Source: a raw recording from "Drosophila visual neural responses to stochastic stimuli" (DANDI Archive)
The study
The authors image neurons of the motion-detection circuit in the optic lobe of living fruit flies by two-photon microscopy during visual stimulation. They alter ion channel expression in single cell types to ask how the timing of excitatory and inhibitory inputs sets the speed tuning of motion detection. Mi4 is an inhibitory medulla input to the direction-selective T4 cells.

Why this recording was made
It is one of many, collected to measure the visual responses of individual cell types with and without manipulation. This is a control female (Mi4_GC6f, no manipulation listed); other flies in the set carry RNAi against the calcium channel cacophony in Mi4. One panel: GCaMP6f in Mi4 neurons (brighter as calcium rises), excited at 930 nm. 195 frames, 0 to 59.69 s, each the average of 4 raw frames at a stated 13 Hz (about 0.31 s per frame), which blurs faster changes; the file's series header says 3 Hz, taken to be an error. It is an excerpt (raw frames 6879-7658 of 11577), apparently already motion-corrected, smoothed by 1 px, with fixed contrast. Scale, orientation and the stimulus during the clip are not recorded. Stripes or uniform flicker are probably stray stimulus light. The clip was not chosen for its content and may be uneventful.

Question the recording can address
Does Mi4 fluorescence change during the clip, and if so where, when and how uniformly across the field?

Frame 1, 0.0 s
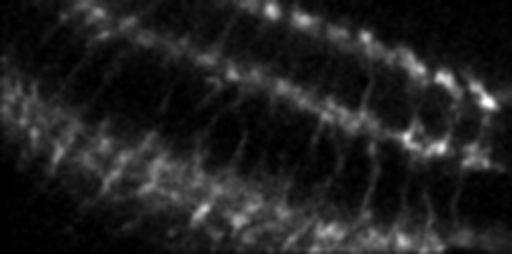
Mi4 neurons repeat column by column across the medulla, and their GCaMP6f-filled processes form three bands joined by thin neurites: two narrow layers of varicosities and one broad, tangled layer. Mi4 is known to arborize in outer medulla layers around M2-M5 and again in M8-M10, so the narrow bands are probably outer arbors and the broad one the deep arbor, although orientation is not recorded. No cell bodies are evident in this plane.

In earlier work, Mi4 behaves as a GABAergic ON cell: brightening in its small patch of visual space raises its calcium slowly and persistently. In M10 it inhibits T4 dendrites on the side that preferred-direction motion reaches last, so the timing of its inhibition helps set direction and speed tuning. Calcium entry through channels such as cacophony couples voltage to transmitter release; this unmanipulated fly provides the reference.

At this moment the arbors carry uneven signal. Varicosities in the two narrow layers are brightest toward one end of the field, the deep arbor has scattered bright terminals, and the connecting neurites are dim, as expected for thin processes holding little indicator. One frame cannot separate active columns from differences in expression, arbor density or focus, so it serves only as a starting level.

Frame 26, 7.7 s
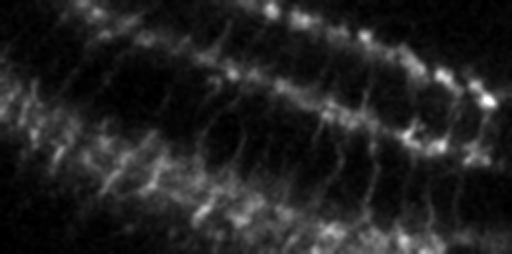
Mi4 columns at the dim end of the field, far from the brightest varicosities, probably lose and then regain calcium. Their middle-layer tufts brighten until about 1 s, fade gradually to about half that level by 5 s, stay low until 6.8 s, then climb steeply to 7.7 s. The deep arbor at that end follows more weakly, as expected if whole columns change. Neighbouring tufts and neurites keep their outlines, and the bright end shows no comparable change, so a field-wide loss of focus does not explain it, although a slow local tilt cannot be excluded. A rise like this would fit an ON response, but the stimulus is unrecorded.

At 3.7-4.0 s the brain probably also moves briefly in depth. Deep terminals blur, other stretches of neurite come into view, and a round bright structure appears beside one end of the deep arbor; the original arrangement is back by about 4.6 s. Calcium alone would not exchange which processes are visible. The fading at the dim end began before this movement and continued after it, so the two are separable. The uneven brightness of the outer varicosities stays in the same ranking, so much of it probably reflects indicator amount or arbor density.

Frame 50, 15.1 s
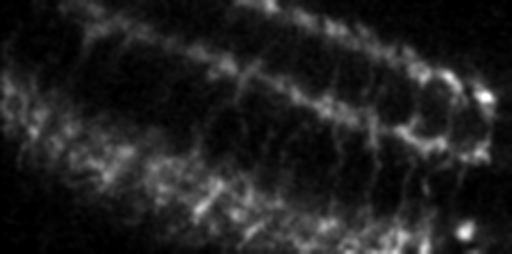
Mi4 columns at the dim end hold a probable calcium plateau and then lose it. Their middle-layer tufts reach a high level by 8.0 s, stay there for about 4 s, and from about 12.3 s fall steadily to roughly half by 14.8 s, while the deep arbor at that end changes in step but less. A rise in under a second followed by a level held for seconds resembles Mi4's known sustained ON response, although the stimulus is unrecorded. Elsewhere the outer varicosities and deep terminals vary little, so the change is regional.

The tissue also sits displaced sideways for much of 8.6-11.1 s, when empty margins open at the edges; the tufts stay bright after these close, so displacement does not explain the plateau.

The fall is nearly complete before the brain, between 14.8 and 15.1 s, probably shifts in depth as it seemed to near 3.7 s. Beaded outer varicosities give way to a more continuous strand, neurite segments are exchanged, and the round structure reappears beside the deep arbor. Its return with the same rearrangement favours movement over a cell switching on. Whether it is a soma, a large terminal or a neurite in cross-section is unclear.

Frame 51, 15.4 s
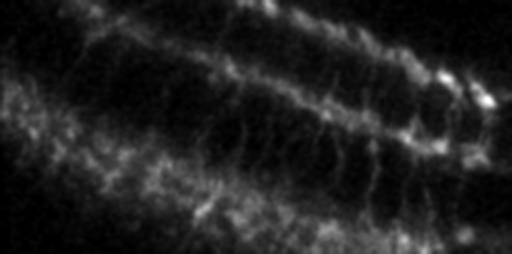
The brain is probably settling back from its shift in depth, so the Mi4 arbors come through the imaging plane in a different arrangement again. Within one averaged frame (about 0.3 s), the round structure beside the deep arbor fades strongly, the outermost bright strand separates again into distinct varicosities, and the stout branch on the middle layer is lost while slender neurites running toward the deep arbor become easier to follow. GCaMP6f can dim in a few tenths of a second, so the fading alone would not exclude falling calcium, but calcium would not redraw arbor outlines and swap neurites at the same moment.

The return looks incomplete: the round structure is still faintly visible and many deep terminals look softer, so their lower brightness cannot be read as inhibition or calcium decay. The middle-layer tufts at the dim end are about a fifth brighter than in the frame before. This could be the start of another calcium rise there, but with movement in the same frame the two cannot be separated.

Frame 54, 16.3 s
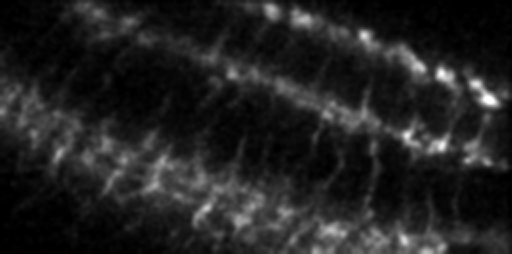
The brain has probably finished settling back in depth, so Mi4 arbors that looked soft at 15.4 s come into focus again without any clear calcium response. Most of the change is done by 15.7 s: the round structure beside the deep arbor is gone, outer varicosities separate into compact beads, and different neurite segments appear. After that the arrangement holds, while deep terminals and fine branches sharpen slightly through 16.3 s. A fast jump followed by slower settling would suit soft tissue relaxing after a brief movement, though its cause is not visible.

Brighter deep terminals and middle-layer tufts are therefore weak evidence for calcium entry, because refocusing gathers the same fluorescence into smaller spots. The brightest outer varicosities keep their ranking. The dim-end tufts regain only a little, still well below their level on the earlier plateau, so a renewed calcium rise there is possible but unproven. With focus restored, single neurites can be followed between the outer and middle layers, as expected for cells that link layers within a column.

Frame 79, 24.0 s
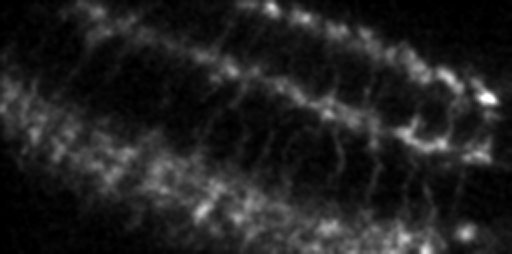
Mi4 columns at the dim end go through another probable calcium rise. Their middle-layer tufts brighten from 16.3 s, stand about 40-50% higher by 18-19.5 s, drop quickly around 20 s and decline unevenly, with a brief partial recovery near 22.5 s, to a level close to the start by 24.0 s. The tufts dim and brighten in place between neurites that stay traceable, and much of the cycle runs while the bright end keeps its arrangement, so local calcium explains it better than movement of the whole brain. Outer varicosities at the bright end hold their ranking and vary little.

Between 23.7 and 24.0 s the brain probably shifts in depth a third time. The round structure reappears beside the deep arbor, the separate middle-layer tufts at the bright end join into a continuous strand, and oblique deep processes give way to a softer texture as different connecting neurites come into view. The same structure returning each time suggests the tissue moves in a similar direction. The episodes are roughly 9 to 11 s apart; three are too few to establish a rhythm, and without a stimulus record, spontaneous movement cannot be told from a reaction to the display.

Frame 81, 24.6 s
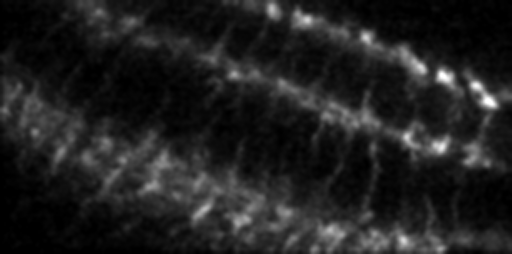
The brain probably springs back to its resting depth, so the Mi4 arbors regain their usual arrangement without a clear calcium response. The shifted view still holds at 24.3 s, with the round structure only dimmer beside the deep arbor. By 24.6 s that structure has gone, the continuous middle-layer strand has separated into two tufts, the outer layer has broken into compact beads, and oblique deep processes are back. A rise in calcium could brighten the beads, but it would not split a strand or swap connecting neurites within one averaged frame.

The same layout after each episode suggests that the tissue recoils elastically rather than drifting. With focus restored, a thin neurite can be followed from the brightest outer varicosities to the middle-layer tuft below, probably linking the layers of one column. Those outer beads now look brighter and better separated, but resampling at a new depth explains this as well as activity would, so it is not evidence of an ON response.

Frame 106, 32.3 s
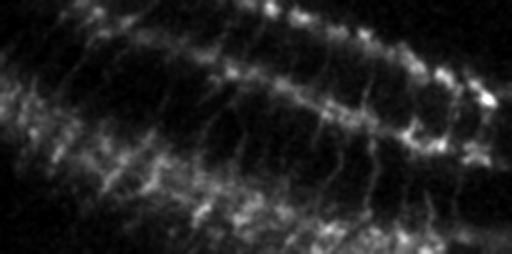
Mi4 columns at the dim end build a third probable calcium rise in the clip after its high start. Their middle-layer tufts climb gradually from 24.6 s, are about 40% brighter by 26.8 s, stay high for about 4 s with one brief dip at 27.4 s, and fall again from about 31.5 s. The deep arbor at that end brightens with them. A level held for seconds and confined to part of the field fits sustained ON activity in a group of columns, with the stimulus unknown. Bright-end tufts and outer varicosities keep their ranking and change far less.

Movement continues underneath. The upper bead of the brightest varicosity pair, brighter at 24.6 s, is soft by 25.8 s, while a thin beaded neurite from the neighbouring varicosity to the middle layer appears and is clear by 27.1 s. Losing one process while gaining another fits a small change in depth better than falling calcium, so the return at 24.6 s was less complete than I suggested. Empty margins also open around 25-26, 27.5 and 28.5-30 s, showing sideways displacement. The high phase spans times with and without these margins, so they do not account for it. The round structure does not reappear.

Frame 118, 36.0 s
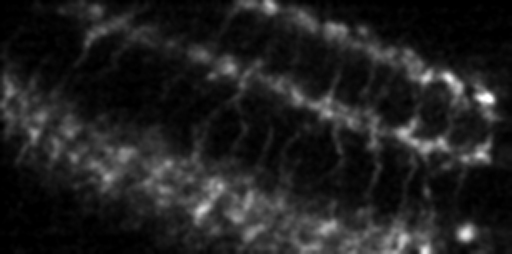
Mi4 columns at the dim end probably lose calcium steadily while the rest of the arbors change little. From 32.3 s their middle-layer tufts fade to about two thirds of that level by 35.1 s and stay low, leaving a gap in the layer between tufts that keep their shape. The outer varicosities and deep terminals hold their arrangement over the same seconds, so the fall is regional and comes before any visible jump. A slow local tilt remains possible, but decay of a sustained response is likelier.

Between 35.7 and 36.0 s the brain probably shifts in depth a fourth time. The round structure reappears brightly beside the deep arbor, the tufts at the bright end merge into a more continuous strand, and different neurites come into view between the middle and deep layers. Outer varicosities dim in some places and form a new bright strand in others, a mixture that resampled tissue explains better than a change in calcium.

The episodes now lie roughly 9 to 12 s apart. Mi4 somata normally lie in the cortex outside the outer medulla, so if the deep layer is assigned correctly, this round structure is probably not a Mi4 soma; a large terminal or a neurite cut across remains possible.

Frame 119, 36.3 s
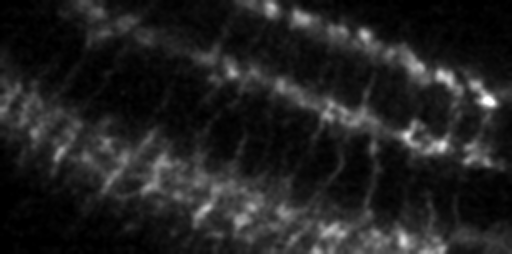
The brain probably recoils to near its resting depth within one averaged frame, ending the fourth shift less than about a second after it began. The round structure beside the deep arbor is replaced by faint haze, the outer strand separates into beads, the middle-layer strand splits again into distinct tufts, and oblique processes reappear in the deep arbor. Neurites between the middle and deep layers are exchanged at the same moment, which a change in calcium would not do.

At the dim end the middle-layer tufts step up by about a quarter. They may be starting another calcium rise, but the recoil happens in the same frame and could produce the step alone.

At the bright end, two roughly parallel neurites now run from neighbouring outer varicosity clusters to separate middle-layer tufts, probably marking two adjacent columns. The brightest outer varicosity keeps its lead at both depths. Other beads and tufts look brighter, but refocusing could explain this. Earlier recoils were followed by slower settling, so small changes in the next frames should be read cautiously.

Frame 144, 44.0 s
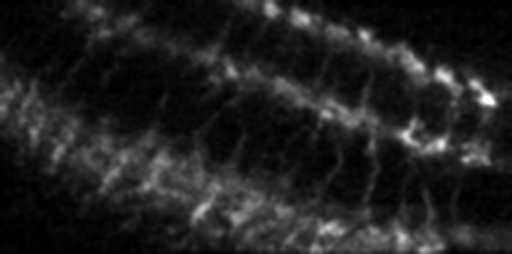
Mi4 columns at the dim end show a strong probable calcium rise and a slow fall. Their middle-layer tufts stay low to 37.5 s, jump within about 0.3 s, and reach their maximum near 40.0 s, some 70% above the level at 36.3 s; they then decline through the rest of the interval, returning to about that level by 44.0 s. The deep arbor of the same end brightens too, whereas the outer varicosities at the bright end barely change. The steep rise comes more than a second after the recoil, and the fall takes about 4 s, so neither matches the jump in depth. Sustained activity in a patch of columns is the likelier reading, though no stimulus record ties it to light.

Smaller structural changes proceed alongside. The neurite below the brightest varicosity fades by 44.0 s while the varicosity stays bright, and the tuft beneath it changes from a branched outline to an arch by about 41.5 s. Empty margins at 40.9-43.1 s show a sideways displacement then, so movement probably causes these changes of outline. The tufts were already fading before the margins opened. The round structure does not reappear.

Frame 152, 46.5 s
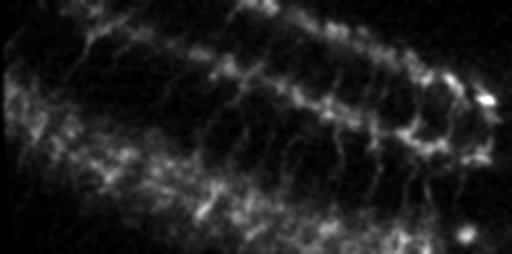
Mi4 columns at the dim end probably continue to lose calcium: their middle-layer tufts fade by a further fifth between 44.0 and 45.5 s, reopening the gap in the layer, while outer beads, the paired tufts at the bright end and deep terminals keep their shapes and ranking. The fall again precedes the movement that follows.

After 45.8 s the brain probably shifts in depth a fifth time. At 46.2 s the outer beads and deep arbor soften while the round structure appears less sharply beside the deep arbor, as expected if that averaged frame mixes two depths. By 46.5 s the round structure is compact and bright, the middle-layer tufts have joined into a strand, and sharp neurites have appeared, including a branched one at the dim end and one linking the outer strand to the farther tuft of the pair. An empty margin along one side, probably left by motion correction, shows that the tissue also moved sideways.

The brightest varicosity keeps its lead, and the dim-end tufts regain little. The gap of about 10 to 11 s falls within the earlier range, making recurrent movement likelier, though its cause remains unknown.

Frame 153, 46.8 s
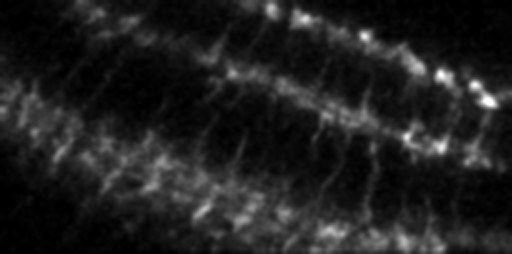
The brain probably recoils from its fifth shift within one averaged frame, about a second after it began, and Mi4 again shows no clear calcium response. The round structure beside the deep arbor is gone, the outer strand separates into compact beads, and the middle-layer strand thins between two brighter tufts. The branched neurite at the far end and the one joining the outer strand to the left-hand tuft are lost, while a long process from the middle layer toward the deep arbor becomes clear. The empty margin closes too, consistent with the sideways part of the movement reversing.

The brightest varicosity regains its upper partner bead and a neurite running to the forked tuft below. That bead and neurite also appeared after the 24.6 s recoil and faded during settling, so their return supports a repeatable path of tissue movement. Brighter beads and tufts here are therefore probably resampled arbor rather than calcium entry.

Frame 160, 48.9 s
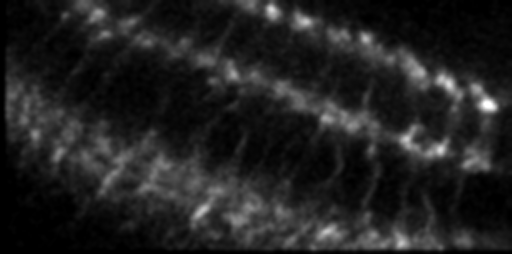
Mi4 columns at the dim end probably take up calcium again. As the brain settles from its recoil, their middle-layer tufts stay low to about 47.4 s and then climb, standing roughly 50% higher by 48.9 s. Most of the climb is over before the tissue is displaced, and outer varicosities at the bright end do not rise with it, so a regional response is likelier than refocusing. Its stimulus, if any, is unrecorded.

At the bright end, structure changes without such a rise. The upper partner of the brightest varicosity is softer by 47.4 s, as after the 24.6 s recoil, which fits relaxation of the tissue. The neurite below that varicosity fades, returns by 48.6 s and blurs again at 48.9 s, so it is fluctuating in and out of focus rather than steadily losing calcium.

Between 48.3 and 48.6 s the tissue moves sideways, and empty margins open along the side and lower edge. Sideways displacement has opened such margins before. Unlike at 46.5 s, no round structure appears and the bright-end tufts stay separate, so it can occur without the full jump in depth. Many processes soften at 48.9 s, which a slight tilt, depth change or motion within the frame could cause.

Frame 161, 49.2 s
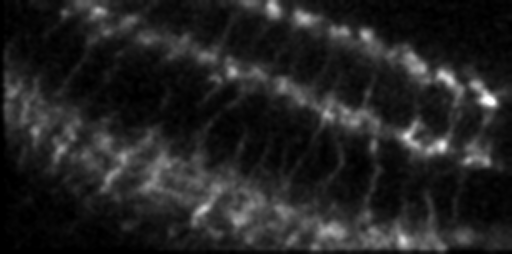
The Mi4 arbors come back into focus within one averaged frame, with no clear calcium response, probably because the tissue has slowed or paused. Thin neurites sharpen together across the field. Several now run between the middle and deep layers, and at the bright end two can be followed from neighbouring outer varicosities, one to the near tuft of the middle-layer pair and one to the arched tuft below the brightest varicosity. Calcium entry would brighten processes without sharpening them all at once.

The margins along the side and lower edge largely persist, so the tissue appears to remain displaced while its detail returns. The softness at 48.9 s was therefore probably partly motion blur within the averaged frame, rather than only the tilt or depth change I suggested.

The round structure stays absent, the paired tufts keep their outlines, and the brightest varicosity keeps its lead. Somewhat brighter tufts and beads are explained by refocusing, and no layer or column rises as a unit.

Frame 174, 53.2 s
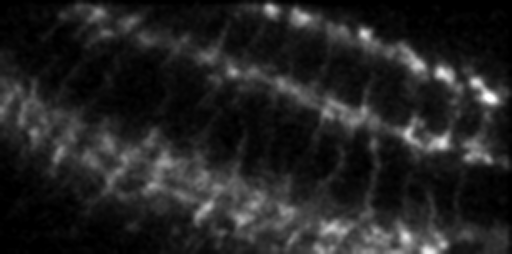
Mi4 columns at the dim end hold a probable calcium plateau and begin to lose it. Their middle-layer tufts stay high until about 51.7 s, with one short dip at 49.8 s, then decline to about three quarters of the starting level by 53.2 s. The deep arbor of that end is bright during the plateau as well. Elsewhere the outer varicosities, paired tufts and deep terminals keep their ranking, while thin neurites flicker in and out of focus. A level held for more than 2 s in one patch of columns again resembles sustained ON activity, although no stimulus is recorded.

The tissue also changes position. The margins that had come and gone close by 52.6 s, and at 53.2 s a margin opens on the opposite side as more deep arbor comes into view, so the displacement reverses past its earlier position. At the same time the upper partner of the brightest varicosity becomes a compact bead, the arched tuft below regains a forked outline, and the neurite from the neighbouring varicosity breaks into faint beads. These exchanges fit movement, so the bead's brightening is weak evidence for calcium entry. The last part of the dim-end fall coincides with this shift and is less certain than its start.

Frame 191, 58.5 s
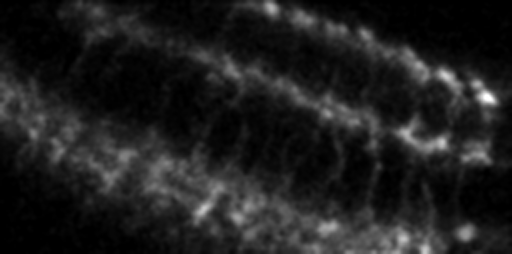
Mi4 columns at the dim end probably lose calcium over several seconds. Their middle-layer tufts hover until about 54.2 s, then fade to little more than half by 57 s, and recover only slightly by 58.2 s. The tissue meanwhile rests in one displaced position, with a margin along one side from 53.2 to 57.8 s and the bead-and-fork arrangement at the bright end preserved, so this fall takes place in a nearly constant view. Outer beads and the main deep terminals keep their shapes and ranking; the fork and one of the paired tufts dim by a smaller amount.

Between 58.2 and 58.5 s the brain probably shifts in depth for a sixth time. The round structure is back beside the deep arbor, the paired tufts are joined by a more continuous strand, the forked tuft flattens, and the neurite from the brightest varicosity is largely lost while others between the middle and deep layers change. The tufts remain partly distinct, so the shift may be smaller than before or caught partway. Dimmer beads and softer deep terminals in this last frame are therefore not evidence of falling calcium. The gap of about 12 s fits the earlier 9 to 12 s range, strengthening recurrent movement, still of unknown cause.

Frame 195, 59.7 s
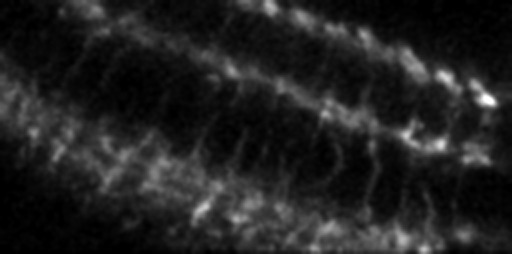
The brain probably moves back and forth in depth rather than recoiling within one averaged frame, while Mi4 columns at the dim end may be starting another calcium rise. The round structure beside the deep arbor dims at 58.8 s, strengthens slightly at 59.1 s, is essentially gone at 59.4 s and is faintly back at 59.7 s. The paired middle-layer tufts follow suit: joined at 59.1 s, more distinct at 59.4 s, partly joined again at 59.7 s. The neurite from the brightest varicosity to its forked tuft is traceable only at 59.4 s. Linked changes in which processes are visible fit movement, though averaging may hide faster motion.

The dim-end middle-layer tufts are more than half again as bright at 59.7 s as at 58.5 s, with the largest step in the last frame. Earlier rises there followed similar low phases, but this one overlaps the movement and the clip ends before a plateau could be seen.

This control fly's arbors therefore behave unevenly: the bright end keeps its ranking and changes mainly with movement, while the dim end repeatedly brightens and fades over seconds, probably through calcium. Without a stimulus record, these rises cannot be tied to light.

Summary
Mi4 neurons repeat column by column across the medulla. Here two narrow varicose layers, probably the outer arbors, are joined by thin neurites to a broad layer that is probably the deep arbor. In earlier work, Mi4 responds in a sustained way and contacts T4 dendrites on the null side [PMC7069908]; its GABAergic input there is thought to suppress T4 [PMC6338461].

In this control fly, two processes overlap. Mi4 columns at one end of the field, opposite the brightest outer varicosities, repeatedly brighten and fade over seconds, probably as calcium rises and falls. Separately, the brain probably shifts in depth near 3.7, 15.1, 24.0, 36.0, 46.5 and 58.5 s, each time exposing a round structure beside the deep arbor while other processes are exchanged. Most shifts reverse within about a second and are followed by settling; the last wavers to the end. Sideways displacements also recur, mainly at 8.6-11, 25-30, 41-43 and 48.6-52.3 s, and in the opposite direction from 53.2 s.

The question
Yes, probably, in part of the field. Middle-layer tufts at the dim end are high near 1, 8-12, 18-19.5, 26.5-31, 38-41 and 48.5-52 s, and low near 5-7, 15, 24, 35.5, 46 and 57 s, a cycle of about 10 s. Responsive tufts are about 1.6 to 2 times brighter in high than in low phases, and the deep arbor of that end about 1.3 to 1.4 times. Some rises take about a second or less, and plateaus of several seconds resemble a sustained ON response. The change is far from uniform: the brightest outer varicosities stay within several per cent outside movement, and much of the deep arbor changes little. The falls begin while the view is steady and neighbouring tufts keep their outlines, so calcium is likelier than movement, although slow local tilt cannot be excluded. Another control fly shows a similar cycle of about 10 s in the matching part of the arbor. Without a stimulus record, the response cannot be tied to light. One control clip says nothing about cacophony's effect.

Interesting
1. Only a patch of columns cycles strongly. The pattern is clear; its cause is not. Those columns may look at the part of the visual field that the display stimulates, or they may be modulated from within. Logging the stimulus, mapping receptive fields and co-expressing a red reference would separate these from movement.

2. Five of the six depth shifts fall within about 1.5 s of a low phase in the cycling columns, just before or as they brighten again. A display change could both drive Mi4 and startle the fly, movement could alter the signal, or the timing could be chance. The first shift, which comes midway through a fall, does not fit. Filming the body alongside a logged stimulus would test this.

3. Outer varicosities stay brightest toward one end. Expression, arbor density, imaging depth or resting calcium could contribute; a red reference would correct for indicator amount and focus.

4. The round structure lies beside the deep arbor, away from where Mi4 somata are expected. Another control shows bright bodies in a similar place, so it is probably a recurring anatomical feature rather than a chance event: a large terminal, a neurite in cross-section or another labelled cell. A z-stack with a nuclear marker, or sparse labelling of single Mi4 cells, would identify it.

